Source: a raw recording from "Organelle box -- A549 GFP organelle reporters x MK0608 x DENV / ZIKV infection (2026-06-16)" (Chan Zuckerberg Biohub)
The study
Live human lung adenocarcinoma cells (A549), carrying a GFP organelle marker and an mCherry virus reporter, are filmed with or without dengue or Zika virus, and with the replication inhibitor MK-0608 or its solvent DMSO.

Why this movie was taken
It is one of 16 fields of well C1, dengue virus plus DMSO (vehicle); uninfected and MK-0608 wells were filmed for comparison. Top left: GFP-SEC61B, an endoplasmic reticulum marker (maximum projection, perhaps not the cells' whole depth). Top right: label-free phase, one plane. Bottom left: mCherry pAL40, a dengue infection sensor; from general knowledge, such sensors are anchored in the endoplasmic reticulum and are designed to enter the nucleus if the viral protease cuts them. Bottom right: merge, GFP green, mCherry magenta. Spinning-disk confocal, 0.353 µm per pixel. Only 4 frames, at 0, 6, 12 and 18 h after the first; filming began a few hours after virus was added (exact delay and dose not given). Cells may move, divide or detach unseen between frames. Contrast is fixed, gamma 0.7; bright parts can saturate; bleaching, drift and focus are uncorrected. Nobody chose this field for what it shows.

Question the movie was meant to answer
Do the distribution and brightness of the reticulum marker and the sensor, or the cells' appearance, change over 18 h, and in which cells?

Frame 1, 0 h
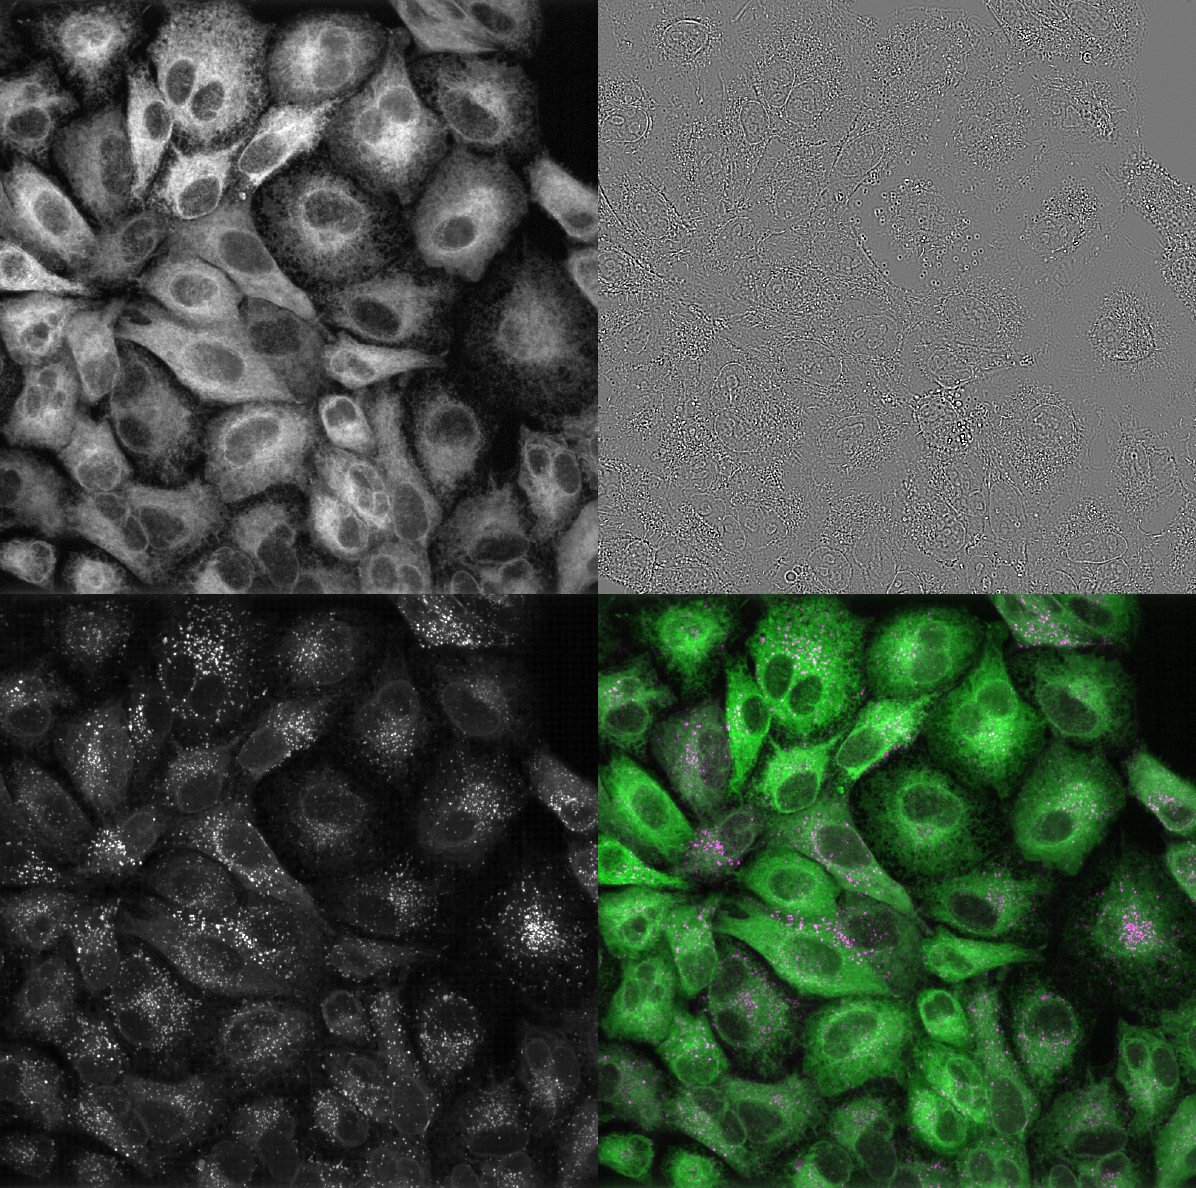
These A549 lung epithelial cells carry the two parts that dengue brings together: an endoplasmic reticulum (ER) and a sensor for the viral protease. SEC61B belongs to the channel that threads new proteins into the ER, so its GFP tag outlines the nuclear envelope and the connected sheets and tubules. Dengue, as known from other work, translates its polyprotein at this membrane, cuts it partly with its NS2B-NS3 protease and folds the membrane into replication sites. If that protease cuts pAL40, the freed mCherry should move into the nucleus. With only DMSO present, nothing blocks replication, so the film asks which cells reach that stage and what happens to their ER.

At this first time point, no cell shows clear sensor release: nuclei are darker than or similar to their surroundings in mCherry. The ER looks ordinary, with a nuclear rim, dense membrane around it and a lacy periphery in well-spread cells. Most cells are flat and attached, some with two nuclei. Marker levels differ between cells, probably through unequal expression. Much of the sensor sits in bright puncta, often clustered beside the nucleus; these may be lysosomes holding mCherry, which resists degradation, or aggregates, so they do not themselves indicate infection. Early infection below the sensor's detection remains possible.

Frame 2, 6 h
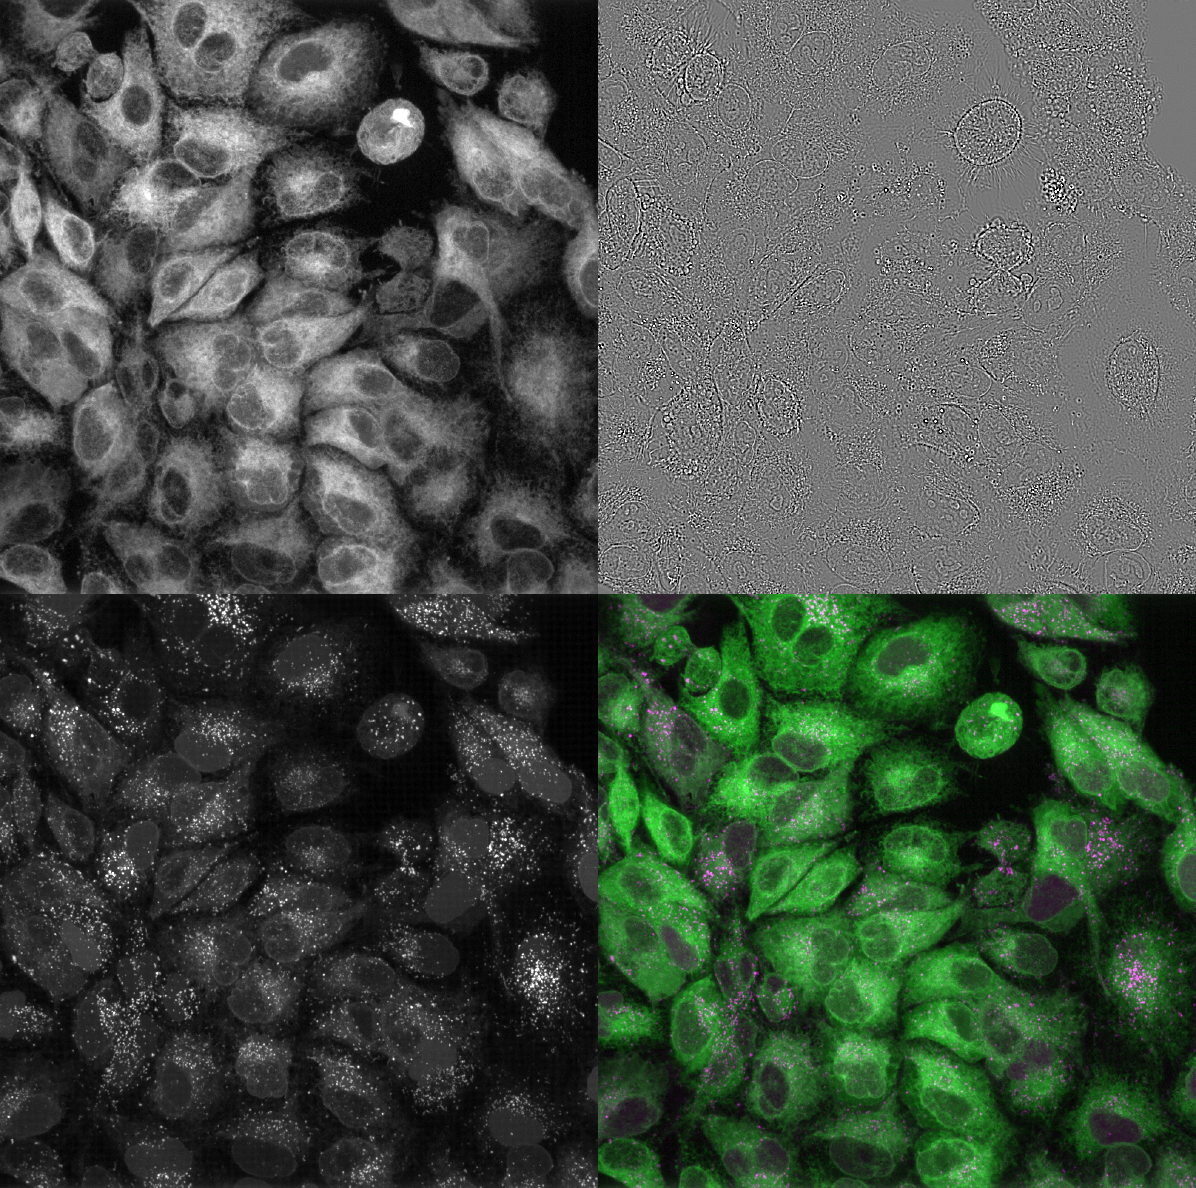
The sensor has begun reporting dengue protease activity: mCherry now fills some nuclei evenly, whereas at 0 h nearly all were dark or matched their surroundings. About a third of the nuclei measured (12 of 40) exceed the nearby diffuse sensor by at least 1.3-fold, against one of 32 at 0 h. This suggests that viral RNA has been translated and NS2B-NS3 is cutting pAL40, releasing mCherry from the ER membrane for nuclear import. Two uninfected fields, with and without MK-0608, show no such filling, so cleavage without virus is an unlikely cause. Release is uneven: other nuclei barely match the cytoplasm, and those of the large binucleate cell remain dark, so cells probably differ in virus received, time of entry or sensor level.

The ER mostly keeps its nuclear rim and lacy edge, so sensor release precedes any gross ER reorganisation. Dense ER beside a few indented nuclei is no clear sign of remodelling, because similar regions existed at 0 h and also occur in uninfected cells. The puncta persist. Two small cells joined by a narrow bridge are probably finishing division. Another has rounded on retraction fibres with an intense SEC61B clump; it may be in mitosis or under stress.

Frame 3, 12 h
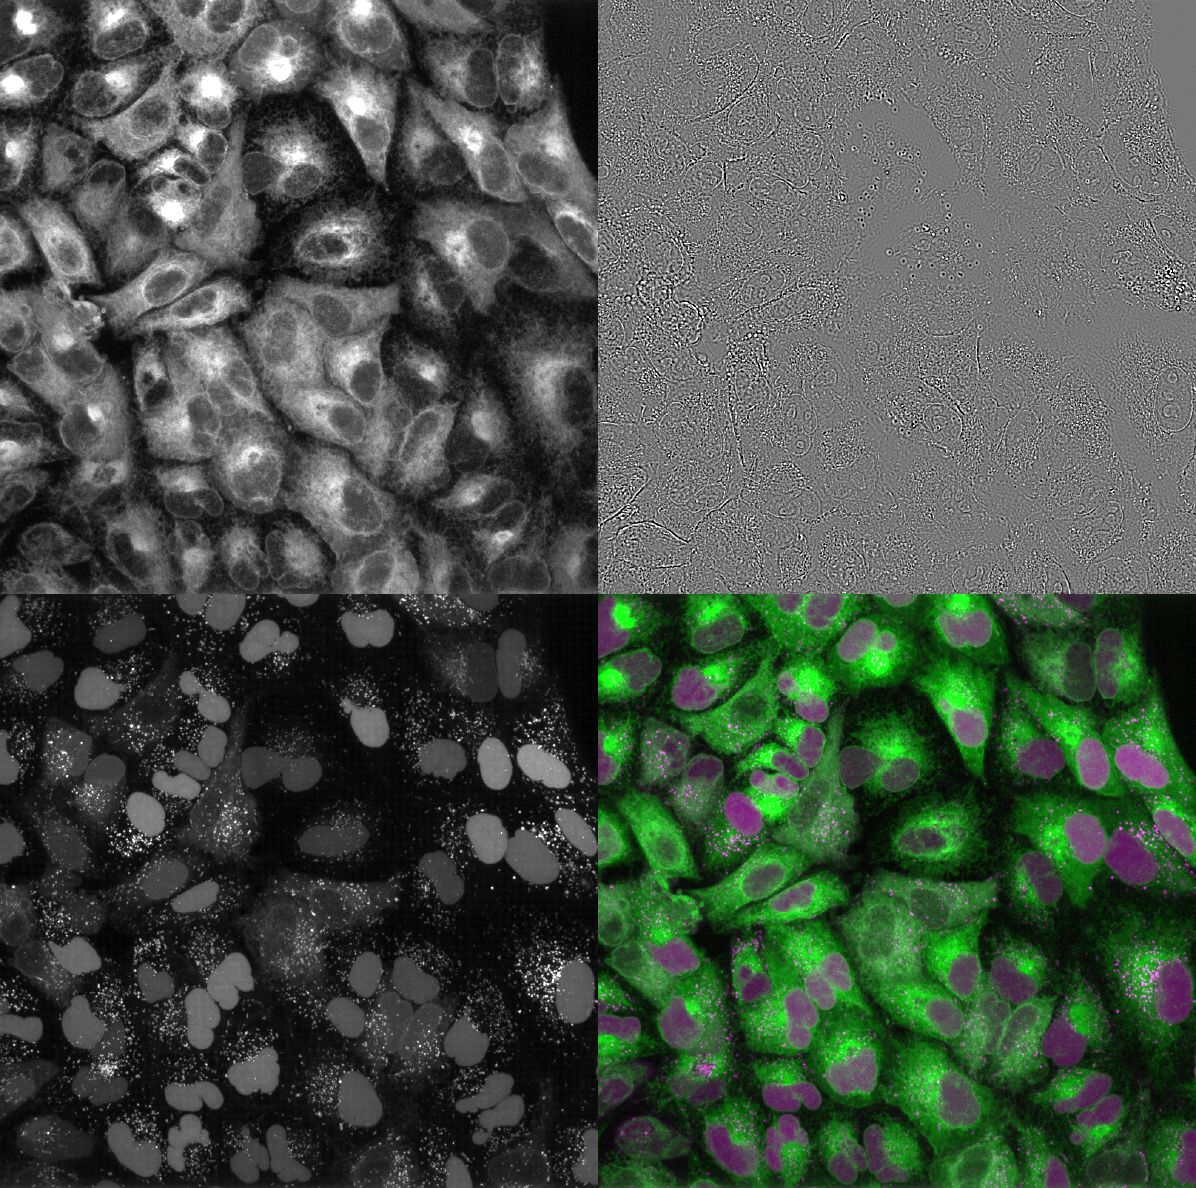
Dengue protease activity has now spread to most cells, and the ER is reorganising in the same cells. Nuclear mCherry far exceeds the 6 h level while the cytoplasm around many of these nuclei has darkened between the puncta, as expected if NS2B-NS3 keeps cutting the membrane-bound sensor and the nucleus collects the product.

In many of these cells SEC61B has gathered into a bright mass beside the nucleus, leaving a thinner periphery. Uninfected fields show no such rise in concentrated ER over the same hours. The mass probably contains viral replication membranes and crowded ER, as flaviviruses including dengue gather ER into perinuclear replication compartments [PMC10754076], though this resolution cannot show them and ER stress could contribute. Many nuclei are indented or kidney-shaped against the mass, but lobed nuclei also occur in uninfected cells, so nuclear shape alone is weak evidence of infection.

A few cells keep dim nuclei, diffuse cytoplasmic sensor and evenly spread ER, so the two changes largely go together, but not strictly: some cells with clearly filled nuclei still have evenly ringed ER. One binucleate cell has dense ER and only moderate nuclear signal, yet its cytoplasm has already cleared, so it probably carries less sensor rather than less cleavage.

Most cells remain attached; one at the left edge is blebbing. The rounded cell is no longer identifiable, so its fate is unknown.

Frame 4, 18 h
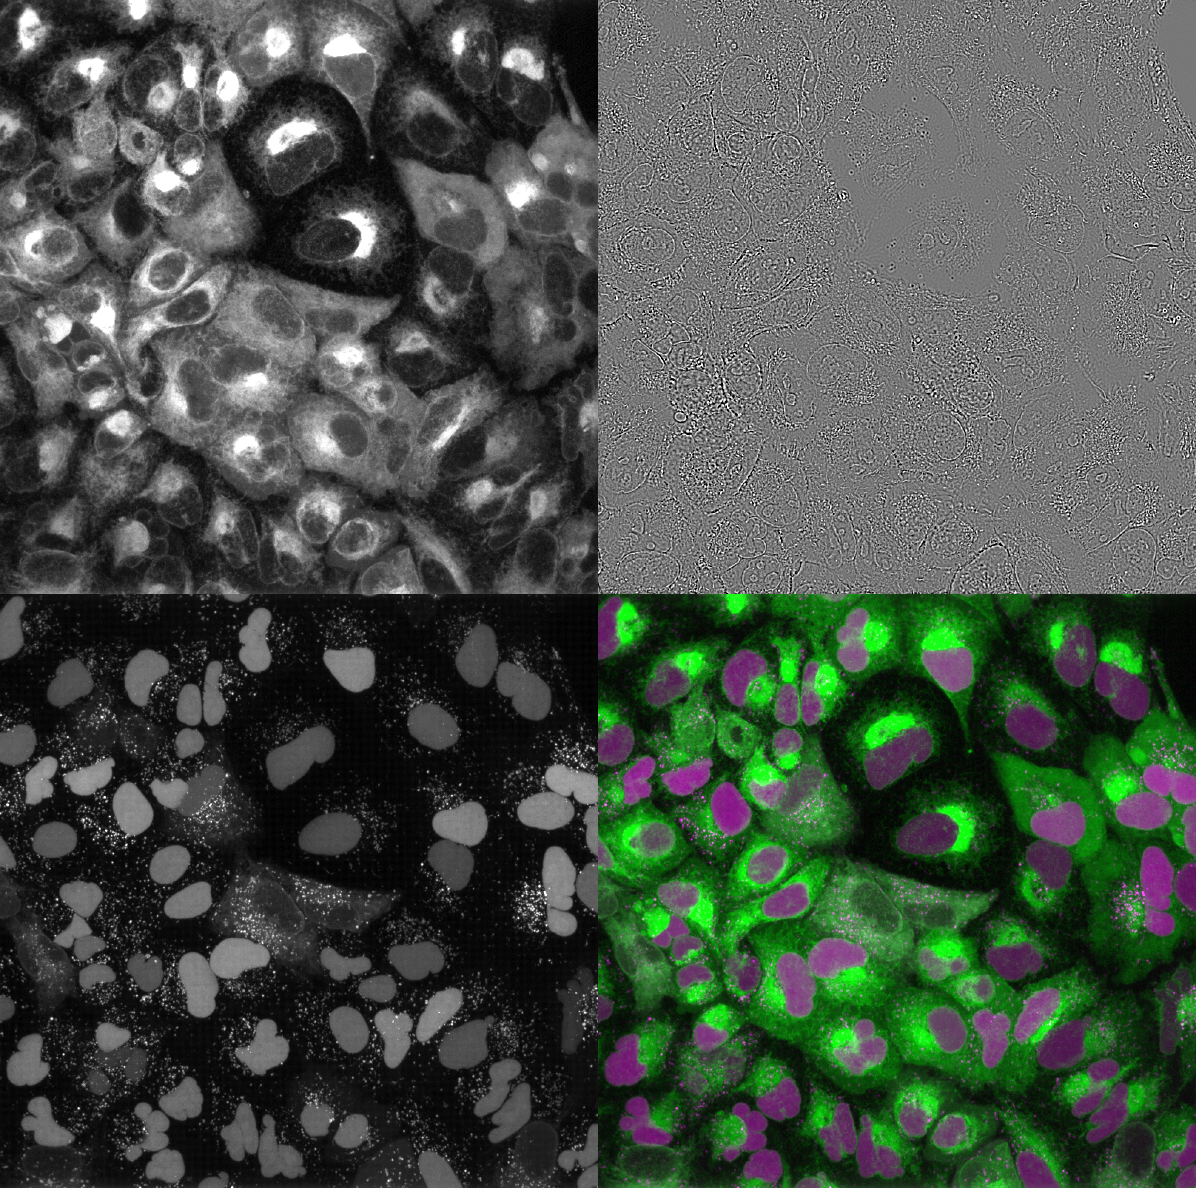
Many infected cells have compacted their ER into dense masses against the nucleus, while sensor release has reached cells that lagged. SEC61B has condensed from a graded haze at 12 h into bright, sharply edged caps or crescents. Two cells beside the central gap show this best, with thin lacy ER beyond the cap: their very bright ER grew from roughly 4 to 24 to about 75 to 90 square micrometres, and nuclei that already held released mCherry at 12 h hold 1.5 to 2 times more. Work on Zika virus found that such ER clusters move to the perinuclear region without microtubules or actin [PMC10754076], so viral proteins may drive the gathering here.

Condensation does not run one way in every cell. A responder right of the gap, probably the same cell as at 12 h, has lost most of its broad ER mass and keeps only a small patch in an otherwise even, brighter ER, although its nuclear mCherry rose. Its ER may have dispersed or the cell changed shape.

Indented and lobed nuclei are about as common as at 12 h. They retain mCherry, so import and the nuclear barrier seem largely intact. Most of the brightest nuclei gained little and some dimmer ones nearly doubled, though others barely changed, so staggered infection and unequal sensor levels probably both contribute.

The large central cell and its tapered neighbour still have dark nuclei, cytoplasmic sensor and evenly spread ER, linking ER condensation to protease activity in most cells. Uninfected fields develop neither sensor release nor a rise in condensed ER, so marker aggregation alone is an unlikely explanation. Most cells remain attached.

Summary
Dengue translates its polyprotein at the ER and, as known from other work, turns this membrane into replication sites. Here pAL40 reports cleavage, probably by the viral protease, and SEC61B follows the ER. At 0 h nuclei showed no clear sensor release, and the ER formed nuclear rims, dense perinuclear membrane and lacy edges. By 6 h about a third of measured nuclei held weak, even mCherry while the ER was still largely ordinary. By 12 h most nuclei were bright and the surrounding cytoplasm had lost diffuse sensor. In many of the same cells, SEC61B formed bright masses beside the nucleus. By 18 h these masses were sharper and denser, some dimmer cells had caught up, and one responder had instead lost most of its mass. A few cells kept dark nuclei and evenly spread ER. Most cells stayed attached. The likely order is therefore viral translation, sensor cleavage, then ER reorganisation, without widespread cell loss, although unseen detachment or replacement between frames remains possible. A similar dengue sensor in another cell line entered nuclei from about 8 h after infection as perinuclear ER brightened [PMC9640912].

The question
Largely answered for this field. The sensor moves into nuclei weakly at 6 h and strongly in most cells at 12 and 18 h, compared with 0 h. SEC61B concentrates beside the nucleus in many of these cells: the ratio of the brightest ER to typical ER rose from 3.3 at 0 h to 3.9 at 12 h and 4.8 at 18 h. A second field of the same well did the same. Two uninfected fields, one with DMSO and one with MK-0608, showed neither sensor release nor a rise in ER concentration. In two dengue fields given MK-0608, release was delayed to 12 and 18 h and reached fewer cells, with little ER condensation. This supports dengue infection as the cause and suggests that replication promotes both responses, but with one well per condition it does not establish reproducibility. Phase shows no comparable change: most cells remain spread. Lobed nuclei also occur in uninfected cells and did not become more common from 12 to 18 h. The non-responders, including the large central cell and its tapered neighbour, show that the responses usually go together. Six-hour gaps limit tracking and exact ordering, saturation hides the densest ER, and maximum projection cannot separate gathered membrane from thicker cytoplasm or added marker.

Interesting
1. A few cells beside responders still keep diffuse cytoplasmic sensor at 18 h. They may have escaped infection, been infected late, or been protected by interferon; the observation is firm, the cause open. Staining for viral RNA and an interferon-induced protein, with and without a JAK inhibitor, would help separate these.

2. Sensor release and ER condensation can part. With MK-0608, many nuclei fill by 18 h while the ER stays mostly ordinary; here, a responder right of the gap had a broad ER mass at 12 h but only a small patch at 18 h. Condensation may need more viral product than sensor cleavage does, or may simply come later, and it may sometimes reverse. Confidence is moderate for the drug fields and lower for the single cell, matched across six hours. Hourly z-stacks continued past 18 h, followed by NS3 and double-stranded RNA staining, would test this.

3. Cytoplasmic puncta persist while the diffuse sensor is depleted, and they are equally obvious in uninfected cells, so they form without viral cleavage. They are probably a pool the viral protease cannot reach, perhaps mCherry in lysosomes, where it is known to stay fluorescent [PMC3931630]. Persistence is clear; the location is a guess. LAMP1 staining and blots for sensor fragments would test it.

